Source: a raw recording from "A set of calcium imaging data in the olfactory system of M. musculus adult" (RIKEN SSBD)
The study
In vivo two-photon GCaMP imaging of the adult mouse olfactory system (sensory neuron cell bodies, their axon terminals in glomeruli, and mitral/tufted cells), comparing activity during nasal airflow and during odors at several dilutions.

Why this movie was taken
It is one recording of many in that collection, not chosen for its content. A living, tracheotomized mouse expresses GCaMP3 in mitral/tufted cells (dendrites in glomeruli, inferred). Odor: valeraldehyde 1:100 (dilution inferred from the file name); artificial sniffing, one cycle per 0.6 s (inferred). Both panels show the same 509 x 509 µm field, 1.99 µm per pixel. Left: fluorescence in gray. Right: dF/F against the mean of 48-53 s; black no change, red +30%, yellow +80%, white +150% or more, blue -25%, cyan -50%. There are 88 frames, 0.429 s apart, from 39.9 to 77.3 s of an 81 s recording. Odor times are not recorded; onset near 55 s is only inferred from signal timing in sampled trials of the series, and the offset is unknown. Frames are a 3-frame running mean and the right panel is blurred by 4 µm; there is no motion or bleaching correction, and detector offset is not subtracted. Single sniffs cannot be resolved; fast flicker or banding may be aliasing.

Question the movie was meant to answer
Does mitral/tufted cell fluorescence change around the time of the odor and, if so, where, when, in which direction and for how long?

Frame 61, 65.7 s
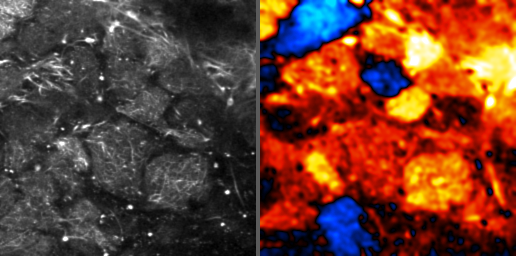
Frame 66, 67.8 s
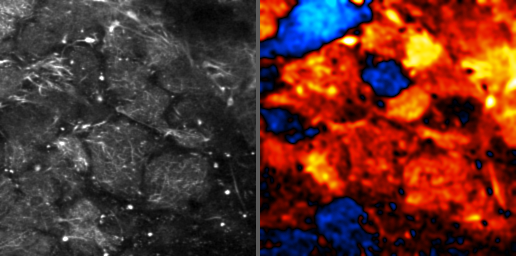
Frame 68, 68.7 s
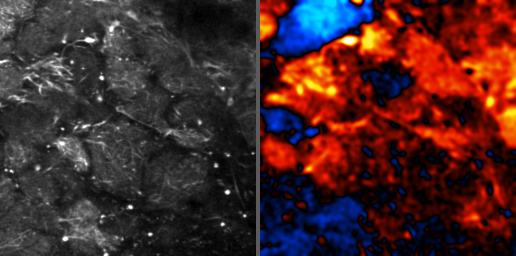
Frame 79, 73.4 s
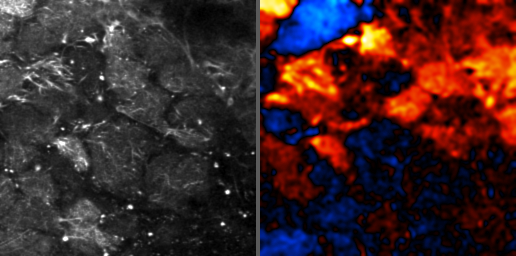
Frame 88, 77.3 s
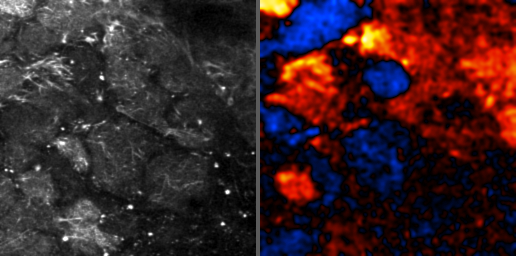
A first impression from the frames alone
One apparently uniform responder splits into two halves after the shared drop: a striated half stays active, the other returns to baseline. Seen: at 56-67 s the whole territory is raised as one patch. From 68.7-69.6 s the half next to the bright textured glomerulus goes near or slightly below reference. The half with coarse parallel dendrites stays clearly raised, strand by strand, to 77.3 s with a fairly sharp border. The notes treat this as one territory. Inference: either two neighboring glomeruli with similar odor drive but different offset behavior, or one glomerulus whose dendrites (for example, different mitral/tufted subtypes) keep calcium or firing for about 9 s. Persistence confined to a set of dendrites would be a sub-glomerular or cell-type-specific after-activity.

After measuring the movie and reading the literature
Half of an odor-lit patch stays bright
A patch of mouse olfactory bulb that lights up together during an odor divides when the odor apparently ends: a rounded part fades within about two seconds while an adjoining part with coarse dendrites stays bright for at least 9 seconds, in all three recordings of this one field that were opened.

The tests that would decide between two glomeruli and one (tuning to other odors, a z-stack, a filled cell) cannot be run on three recordings of one odor at one dose. One test that could be run, distance-matched correlations, did not support separation. The structure therefore stays open.

What is seen is firm. During valeraldehyde a patch in the upper left brightens to similar dF/F throughout (0.64 and 0.67). Near 68 s, when many glomeruli drop together (taken as odor offset), its rounded right part falls from 0.39 to 0.12 while its striated left part goes from 0.46 to 0.49 and is 0.43 at 73-77 s. This holds in 3 of 3 recordings: the left keeps 98-106% of its late-odor signal, the right 12-18%, and the change maps correlate 0.92-0.97. After 76 s, 97-100% of left pixels still exceed 0.15, against 3-10% on the right.

Processing could not easily make this. The 3-frame mean smears about 1 s, not 9 s; the 4 um blur softens the border but does not create it; and the gray panel, without baseline division or color, shows the same directions. Shifts and saturation are negligible. A single optical section does hide whether strands lie above or beside the rounded part.

Two neighboring units remain the likeliest account (about 65%). The right part has a rounded outline in plain fluorescence that the falling pixels fill, and it fluctuates as one area. But the dark rim is present only in the upper rows, and cross-border pairs correlate as well as pairs within the left part before odor (0.15 versus 0.18) and better during it (0.46 versus 0.24). One glomerulus with two dendrite populations keeps about 20%.

The striated part is not uniform: of 11 strands, 2 rise at offset in all three trials, 3 fall and 6 are flat or mixed. The rise argues against slow calcium clearance as the only cause, for those two strands. The cause of persistence (lingering odor, continued firing, depolarisation, clearance) is untested.

The nearest paper opened, PMC8059884, reports glutamate responses on these dendrites that outlast the odor in some glomeruli and not others. Sister-cell timing diversity is also known (PMC6597857). The source paper could not be read. What remains new is one clear, reproducible example.

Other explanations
1. One glomerulus containing two dendrite populations: about 20%. For: shared onset and amplitude, no rim in the middle rows, cross-border correlation during odor above that within L. Against: rounded outline and coherence of R.
2. Coarse dendrites passing at the edge of or above R, from one or more other units, rather than a glomerular tuft: about 15% as the whole account; it may also hold within the two-unit account. For: L pairs are poorly coherent (r 0.17) and strands differ at offset. Against: strand masks are small.
These three describe structure. As causes of persistence, none excluded: residual odor acting on a sensitive receptor (other upper-field glomeruli stay raised too), continued network or intrinsic activity, or slower calcium clearance in thick dendrites (2 of 11 strands rise, which clearance alone does not explain; the 6 flat or mixed ones do not settle it).
3. Drift, focus, bleaching, display scaling: under 2%.

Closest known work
Nearest opened: PMC8059884 (passages), glutamate imaging on mitral/tufted dendrites. Same: patterns repeat over presentations, differ between glomeruli for one odor, and include rapid return and 'prolonged increases that returned slowly to baseline after odorant offset'. Differs: glutamate not calcium; 2-4 s odor; in the passages read, no adjoining pair with equal amplitude and opposite offset. What is left as new is only this example.
PMC6597857 (passages): diverse response durations, including sister tufted cells of one glomerulus; single inhalations, no odor-offset split.
PMC5890244 (passages): diverse sister mitral/tufted cells, analysed only for the first sniff.
PMC3610170 (passages): glomerular mitral/tufted GCaMP2; sniff bursts at offset can give apparent responses.
Not opened: PMC3761593 (Patterson 2013, odor afterimage; not in the collection) and Matsumoto 2009 (persistent mitral discharge), both known by title from a reference list.

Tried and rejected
My first draft used single hand-placed pairs (cross-border r -0.01 at 20 px against 0.71 in R) as evidence for two units. With 146 cross-border, 565 L-L and 247 R-R distance-matched pairs that separation from L disappeared, so the argument is withdrawn; pairs overlap and are not independent samples. The seed-map contrast (0.51 in R versus 0.02 in L) remains, but shows only that R is coherent. Gray-panel dF/F as an absolute scale was rejected (slope 1.77 against color); used for direction only. First null with 11 pairs rejected. Two-cluster k-means splits the patch left/right, but two clusters were imposed.

